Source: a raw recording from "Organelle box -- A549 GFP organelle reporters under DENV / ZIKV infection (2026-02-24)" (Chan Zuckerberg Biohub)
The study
Live human A549 lung adenocarcinoma cells, each well carrying one GFP-tagged organelle marker (MAP4, TOMM70, VPS35, ATG101, RAB11A or PEX3), are imaged in 3D on a spinning-disk confocal under four conditions: two uninfected replicate wells, Dengue virus and Zika virus. The collection allows organelles to be compared across conditions over time.

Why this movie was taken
It is one uninfected control field, from well B5; nobody chose it for what it shows. Left panel: GFP-tagged RAB11A, a recycling endosome marker, as the archive's maximum projection, which may not span the cells' whole depth; reduced in size, gamma 0.7, fixed contrast, and the brightest parts can saturate. Right panel: label-free phase of the same field, one plane, reconstructed from brightfield. Scale 0.352 µm per pixel. There are only 4 frames, at 0, 6, 12 and 18 h after the first, so cells can move, divide or detach unseen between them. Filming began a few hours after virus was added to the infected wells. No correction for bleaching, drift or focus was added. Machine-predicted nucleus and membrane channels are not shown.

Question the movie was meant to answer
Without virus, what do the RAB11A signal and the cells look like over 18 h, as a baseline for the infected wells?

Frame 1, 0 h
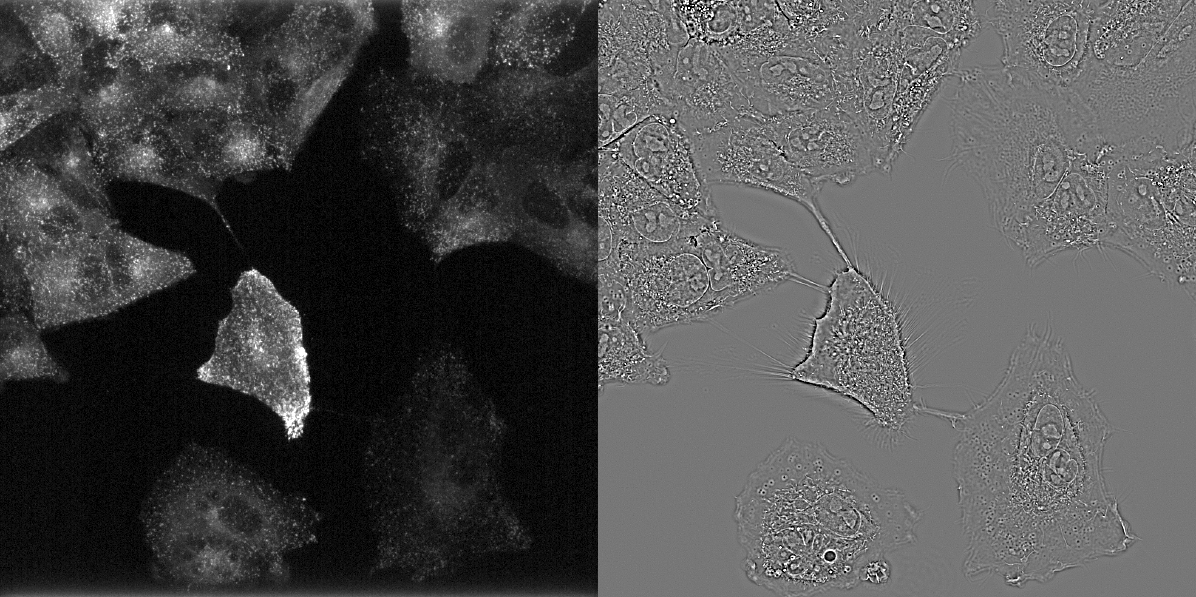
These A549 cells continually internalise membrane and return much of it to the surface. RAB11A, a small GTPase, helps run the slower return route: cargo such as transferrin receptor and integrins collects in recycling endosomes, often clustered near the centrosome, and motors carry vesicles outward along microtubules. Dengue and Zika rebuild ER membranes and use host trafficking, so this well shows how the compartment behaves without virus.

At the start the cells form spread islands with open substrate between them. In most, RAB11A marks scattered puncta extending to the periphery plus a hazier concentration beside the dark nuclear area, the expected arrangement of peripheral carriers around a pericentrosomal pool. Signal differs widely between cells, probably from tagged-protein level and cell thickness.

One compact cell stands out. Its RAB11A is much brighter and piles up at its corners and along one margin, while phase shows fine fibres radiating from its edge and strands linking it to neighbours, one carrying RAB11A signal. The fibres suggest that it has pulled in its margins and left adhesions behind, so it may be retracting while migrating or beginning to round for division; a single frame cannot decide. The lower-right cell appears to contain two nuclei, from either recent division or binucleation.

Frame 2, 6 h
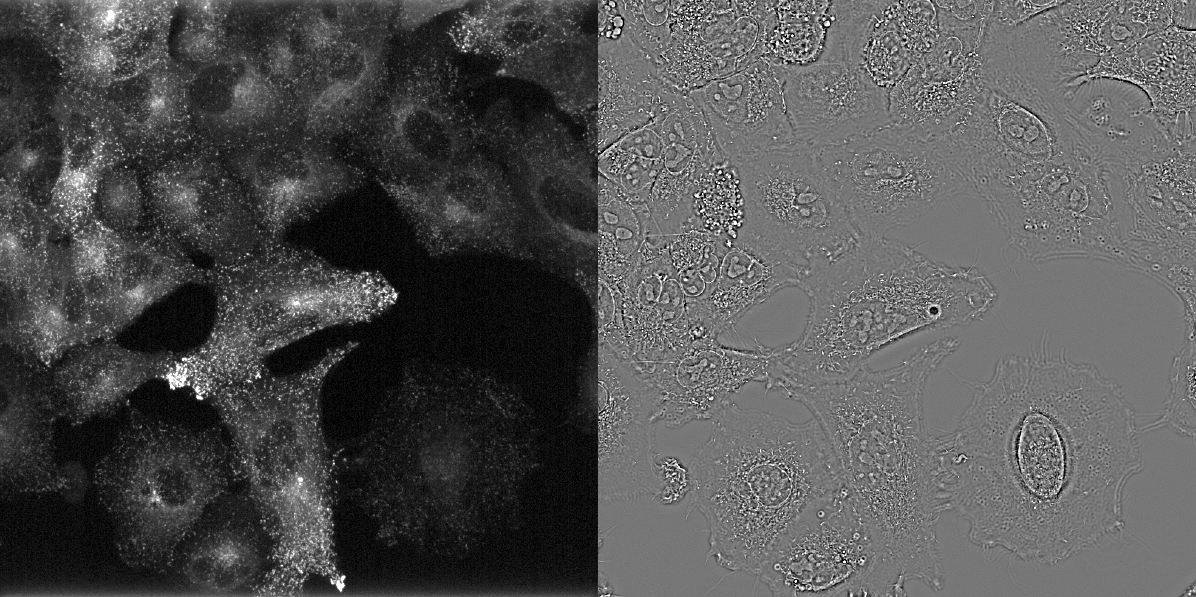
The compact cell has respread during the unseen interval, and it may also have divided. Two spread, elongated cells now lie where it was, both with brighter RAB11A than most neighbours, and no other cell that bright was in view before. Division alone should share one cell's RAB11A between two daughters, yet each cell now carries at least as much total signal as the compact cell did. A thick cell lying partly outside the projection could explain that; so could one cell respreading beside a bright newcomer. No mitotic stage was captured.

Both cells have a juxtanuclear RAB11A focus, consistent with a pericentrosomal recycling pool, and dense puncta at their far ends. The upper one also has a bright clump at its opposite end. In other migrating cells, RAB11 carriers return integrins to the surface, so these tips may be sites of adhesion turnover; thickness or a retracting tail could also concentrate signal.

Elsewhere, cells have spread into the gap between the upper islands and largely joined them, while RAB11A keeps its scattered, perinuclear pattern. In the large dim cell, the granular zone around the two nuclei has given way to one sharply bounded, granular oval about 32 by 16 µm, larger than either nucleus. No nucleus shows outside it and the RAB11A haze lies over it, so it is probably the cell's own centre drawn into a mound, though a cell lying on or inside it is possible. A body packed with refractile granules has also appeared among the upper-left cells.

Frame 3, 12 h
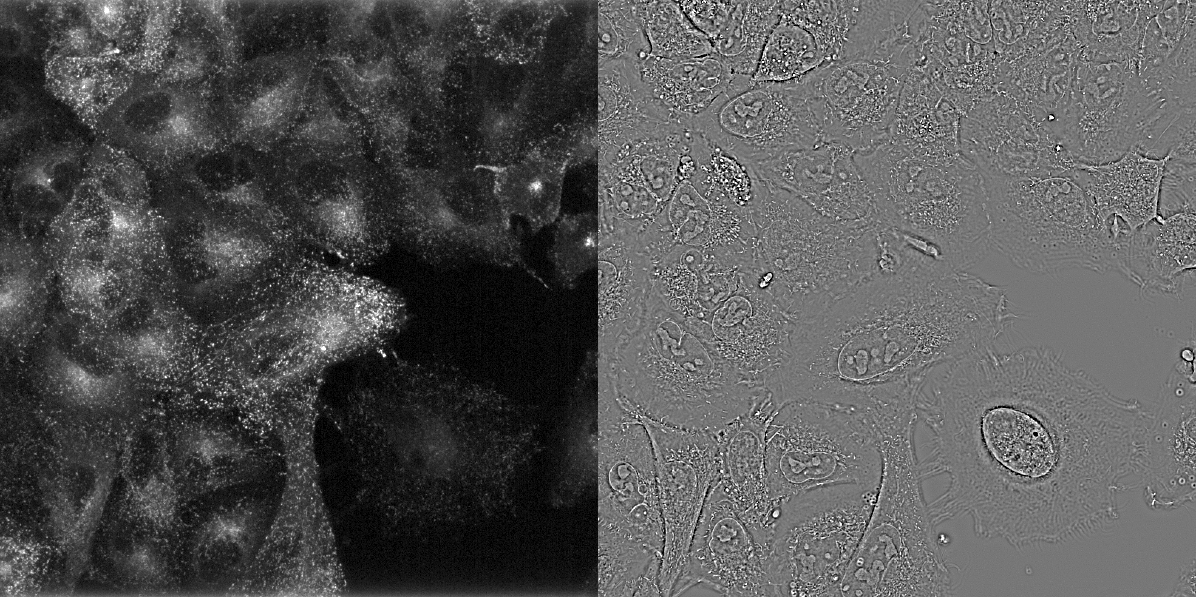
The upper bright cell keeps, and strengthens, a polarity toward the open substrate that was already visible at 6 h. Its RAB11A haze still lies between the nucleus and the free edge, puncta now fill a broadened front, and the clump at the opposite end has dispersed into scattered spots. That clump was therefore a temporary accumulation, perhaps at a retracting tail, rather than a fixed feature. Puncta also line up in rows along the cell, as expected of carriers on microtubules, though no microtubule marker confirms this. The front has advanced only a few micrometres, so polarity has not yet become much net migration.

Its neighbour has stretched into a narrow column, and other cells have spread, migrated or divided to close the gaps to their left. At upper right, two compact, granular cells now meet at a corner, each with one sharp RAB11A focus and no visible nucleus. Such a matched pair suggests daughters of a recent division, each with recycling endosomes gathered at its centrosome; two neighbours retracting together would look similar.

The large dim cell still has one granular oval, wider and turned, with its RAB11A haze over it and no nucleus visible elsewhere, as expected if the mounded centre of the cell persists. The granule-packed body at upper left is still there.

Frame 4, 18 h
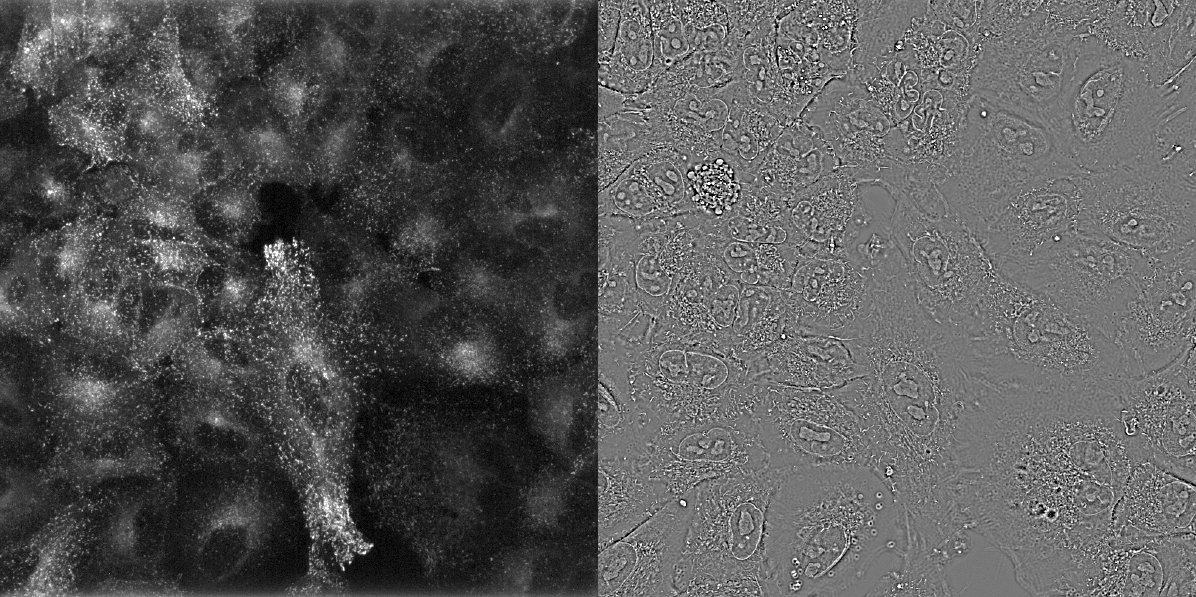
The sheet has nearly closed over the open substrate: bare area was about 40% of the field at 0 h and 15% at 12 h, and is now only a few percent at most. Thin, well-spread cells with dim RAB11A cover most of the right side, and spreading, migration and division could all have contributed. The compact upper-right pair is no longer recognisable among flat neighbours, so that shape was transient.

Only one very bright elongated cell remains, lying across the earlier front's direction, with a central nucleus, haze on both sides of it and dense puncta at both ends. It could be the polarised cell turned around or its column-shaped neighbour moved up, but either way the earlier front did not persist. Its upper end borders a small new gap, which suggests that margin is retracting, though it might be a front.

In the large dim cell's territory the sharp oval has gone, and two nuclei lie side by side in a broad granular zone, as at 0 h. The simplest reading is that one binucleate cell drew its centre into a mound for at least 6 h and has flattened again, rather than digested an engulfed neighbour; replacement by other cells remains possible. The granule-packed body at upper left lies within about 10 µm of its earlier positions and may be a dying cell or a living one loaded with vesicles. Without virus, then, RAB11A keeps its juxtanuclear-plus-puncta pattern while cell shape, crowding and brightness vary widely.

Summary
A549 cells return internalised membrane to their surface through recycling endosomes, and RAB11A marks this compartment as a juxtanuclear haze, probably around the centrosome, plus puncta reaching the cell edge. At 0 h the cells form islands separated by open substrate, with one compact, RAB11A-bright cell between them. By 6 h two spread bright cells occupy its place. Division is possible, but no mitosis was caught and the pair carries more than twice its total signal, so a newcomer is not excluded. RAB11A collects at their ends. One of them already points toward open substrate; by 12 h its front has broadened and its rear clump has dispersed, so that accumulation was temporary. Also at 12 h, two compact cells at the upper right, each with one sharp RAB11A focus, look like recent daughters. By 18 h cells have covered nearly all the gap, and the one bright elongated cell left is oriented differently, with puncta packed at both ends. Spreading, migration and division could all have closed the sheet. Across these changes most cells keep the haze-plus-puncta arrangement, which suggests that recycling membrane is redistributed as cells change shape while its basic layout is maintained.

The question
Partly answered. All four frames show the uninfected pattern: a juxtanuclear RAB11A pool with scattered peripheral puncta, large differences in brightness between cells, and occasional dense clumps at cell ends. Open substrate falls from about 40% of the field to a few percent at most over 18 h, as the cells go from islands to a nearly continuous, flatter sheet. Another field of this well and a field of the other uninfected well close in a similar way. A few cells become compact or granule-packed. An infected well would therefore need to differ by more than this crowding and shape change. The movie cannot give carrier speeds, recycling rates or division counts, because frames are 6 h apart. Intensity trends are unsafe, as spreading, cell replacement and uncorrected bleaching all affect brightness. A few fields cannot measure well-to-well variation.

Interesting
1. RAB11A clumps at cell ends appear at 0, 6 and 18 h, and fill a broad front at 12 h. They could supply integrins to adhesions or gather in retracting tails. Their presence is clear, their role uncertain, and thick edges may contribute. Minute-scale imaging with paxillin and a membrane marker, plus RAB11A knockdown, would test this.

2. The large dim cell shows two nuclei at 0 h, a sharp granular oval at 6 and 12 h, and two nuclei again at 18 h. The RAB11A haze lies over the oval, so the oval is probably the cell's own centre, nuclei included, temporarily drawn into a mound. Confidence is moderate; a cell lying on it or engulfed by it is less likely, and the 18 h nuclei could belong to replacements. 3D imaging with DNA, membrane and LAMP1 markers at short intervals would distinguish these.

3. A granule-packed body stays among the upper-left cells from 6 to 18 h, shifting only about 10 µm between frames. Similar bodies occur in the other uninfected well, so they are not a sign of infection. Confidence is low on whether it is dying or a living cell full of vesicles, and moderate that it is one body. Annexin V, caspase-3 reporters, a lipid dye and frequent imaging would tell.

